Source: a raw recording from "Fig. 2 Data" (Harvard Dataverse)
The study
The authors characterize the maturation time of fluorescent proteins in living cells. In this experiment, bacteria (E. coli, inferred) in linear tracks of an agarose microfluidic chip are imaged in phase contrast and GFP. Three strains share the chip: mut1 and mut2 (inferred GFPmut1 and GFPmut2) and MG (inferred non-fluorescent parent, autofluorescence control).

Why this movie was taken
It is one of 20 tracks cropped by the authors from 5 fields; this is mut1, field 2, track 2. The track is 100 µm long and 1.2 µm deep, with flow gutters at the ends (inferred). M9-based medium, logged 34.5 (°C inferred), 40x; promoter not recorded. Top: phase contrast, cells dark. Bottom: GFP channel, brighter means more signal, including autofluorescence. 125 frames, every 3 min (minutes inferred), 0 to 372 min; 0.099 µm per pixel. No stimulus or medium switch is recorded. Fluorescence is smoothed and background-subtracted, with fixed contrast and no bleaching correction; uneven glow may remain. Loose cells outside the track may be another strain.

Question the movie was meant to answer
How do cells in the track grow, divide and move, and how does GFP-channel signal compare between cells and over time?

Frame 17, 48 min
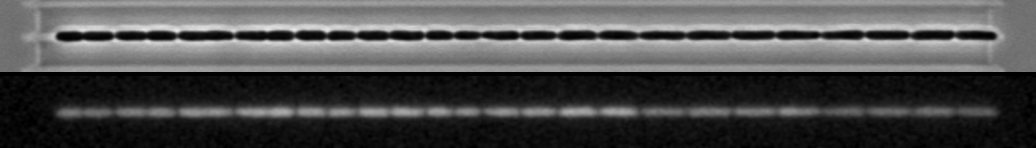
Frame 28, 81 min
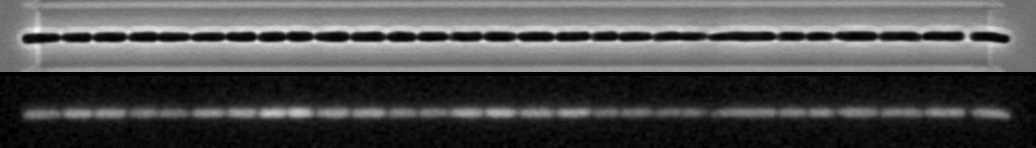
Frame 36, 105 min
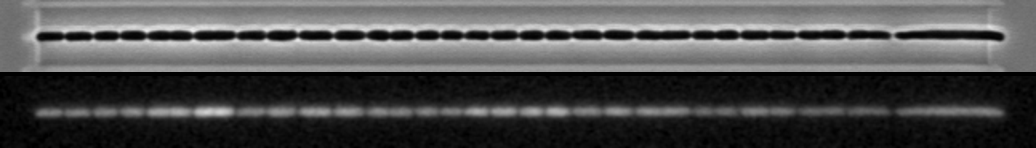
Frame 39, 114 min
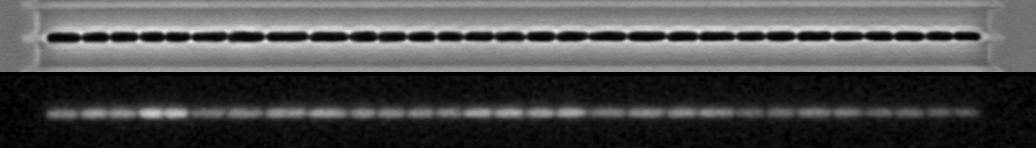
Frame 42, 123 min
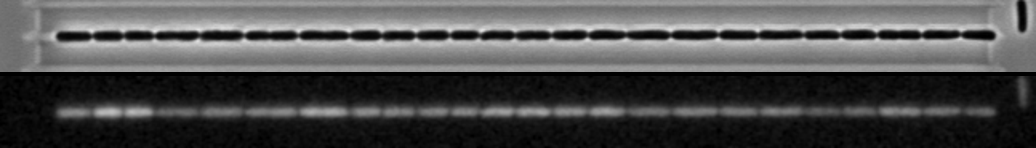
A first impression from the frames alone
Slow growth runs in related sublineages, with a normally growing sister lineage lying between them. Seen: from 153 min two groups elongate with doubling times of about 50-70 min (later about 85-150 min for the slowest cells), against about 35 min for the cells between and around them. The first group stays slow across a division. The second stays slow for more than two hours, even while the row carries its brighter cell about 38 µm to the near mouth. Established: old-pole daughters and cells carrying aggregates can grow more slowly. Inference: an unequally inherited or damaged state explains this better than local starvation, a pinched piece of track or cell-cycle stage. The unusual part is that slowness appears in separated branches of one recent family and skips a branch, as if a predisposition were inherited and then expressed or lost.

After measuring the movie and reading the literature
Slow growth runs in bacterial families, then fades
In one row of dividing bacteria, all four granddaughters of one cell slowed at about the same time, and two outer branches of their descendants stayed slow for one to two and a half hours while the middle branch recovered; inherited slow runs also occur in all five other rows checked.

A bacterium in a one-cell-wide track pushes its relatives towards the ends, so the order in the row records descent. That lets slow growth be assigned to place or to family.

Tests needed and their outcome first. Against a special predisposition: inheritance alone yields as many slow-fast-slow families as seen, in 6 of 6 movies, and joint slowing of four cousins from normal mothers is only suggestively frequent, 6 of 449 against about 2.9 expected. Could not be run: any test of mechanism, as there is no stress or aggregate reporter, and a reading of the source paper.

The pattern itself is seen. One cell at 48 min founds both slow groups. Its two daughters keep the row's pace. All four granddaughters slow to 39-52 min doublings. The outer branches go on at 53-97 min, reaching 165 min in one cell; the middle branch is back to 30-32 min within two generations. One slow line lasts about 160 min while carried 49 um. Doubling times hold under three other segmentation thresholds; two of twelve ancestry links fail at the strictest.

Descent explains persistence better than place. Touching cells of different branches differ threefold, 0.62 against 1.95 doublings per hour. New rate changes are not shared by touching distant kin in any of six rows. Sisters and mothers correlate strongly, great-grandmothers hardly.

Two parts of the first reading fail. The middle branch did not skip the slowness: its founder was slow. And slowness is not confined to one family: 8 of 24 slow cells belong to family 79.

Old-pole ageing is present but small, about 3% over 1,104 sister pairs in six rows, and slow cells are 108 old-pole to 92 new-pole. GFP burden is unlikely, as 2 of 2 MG rows show slow families.

Against this reading: the cousins slowed nearly together at mid-row, edge cells of family 79 slowed mildly then, and cousin correlation in this row is above the simple expectation. A brief local trigger followed by inherited recovery remains possible.

Display and processing: length is measured in phase contrast, which was enlarged 1.6 times but not averaged over time, so smoothing of fluorescence cannot create the effect. The crop loses cells at the ends, so late recovery is often unseen.

Nearest opened paper: Patange et al., multi-generation slow periods tied to RpoS pulses in unstressed E. coli. What remains new is one clear pedigree with branches recovering at different times. Claims are limited to these six rows of one experiment.

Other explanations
Probabilities overlap where causes can act together.
1. Place (starvation, pinched track, pressure) sustaining the slowness, about 3%. Against: fast cells share the positions and times; slow cells stay slow while moving 49 um; no consistent mid-row dip in 6 movies. For: onset at mid-row.
2. Brief local shock at mid-row, then inherited recovery, about 10%. Tested: newly arising rate changes in touching distant kin correlate -0.22, -0.10, -0.03, 0.10, 0.04, 0.12 in main and other3-other7, so there is no general local effect. Against also: sharp edge with family 77 at onset. For: 79's edge cells mildly slow then. A single event cannot be excluded.
3. Old-pole ageing or aggregates as the main cause, about 8%. For: the old-pole sister is slower in 6 of 6 movies, -0.058 +/- 0.006 doublings/h over 1,104 pairs; line 146 to 204 has the oldest right pole. Against: 108 of 200 slow cells inherited the parent's old pole and 92 the new one (15 to 14 in main); the slowest cell, 269, is a new-pole daughter. Non-polar damage is not tested.
4. GFP burden, about 2%. Against: 2 of 2 MG rows show slow families; slow cells in main are not brighter (median ratio 1.02), though other5 gives 1.19 and that is MG.
5. Tracking artefact, about 1%. Against: checks.
6. Predisposition hidden in cell 78, about 6%; see novel case.

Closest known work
Nearest, PMC6297224 (passages read), Patange et al. 2018. Same: prolonged, reversible slow growth in unstressed E. coli, tied to RpoS pulses lasting several generations. Differs: mother-cell lineages with a reporter. Left as new here: only a full side-by-side pedigree in a linear track, showing branches of one family recovering at different times.
PMC3527273 (passages read), Ni et al. 2012. Same: sister sub-lineages diverging in growth, described as pre-disposition and epigenetic inheritance. Differs: streptomycin, microcolonies.
PMC7932692 (passages read), Vashistha et al. 2021. Same: sister growth rates persist together for several generations in one trap. Differs: pairs of lineages only.
PMC12802146 (passages read): mothers grow slower than daughters and aggregates have small effects. Same sign as our old-pole effect; differs in having an aggregate label.
PMC11578582, PMC6792439 (openings only): ageing asymmetry. PMC7018508 (opening only): cousin correlations in mammalian cell cycles.

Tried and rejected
Position effect: no consistent mid-row dip. Shared local shocks between touching distant kin: -0.22 to 0.12. Rates themselves in touching kin at fifth generation or further: 0.49 in other6 and 0.40 in other7 but -0.34 in main, 0.13, -0.04 and -0.24 in other3, other4 and other5; small, inconsistent samples. Brightness as a slow-cell marker: rejected in main. Excess of slow-fast-slow clades: none in 6 of 6. Excess of cousin events: not significant. First tracker failed at several steps; MG rows retracked without fluorescence. The last search was refused, so the literature check is incomplete.

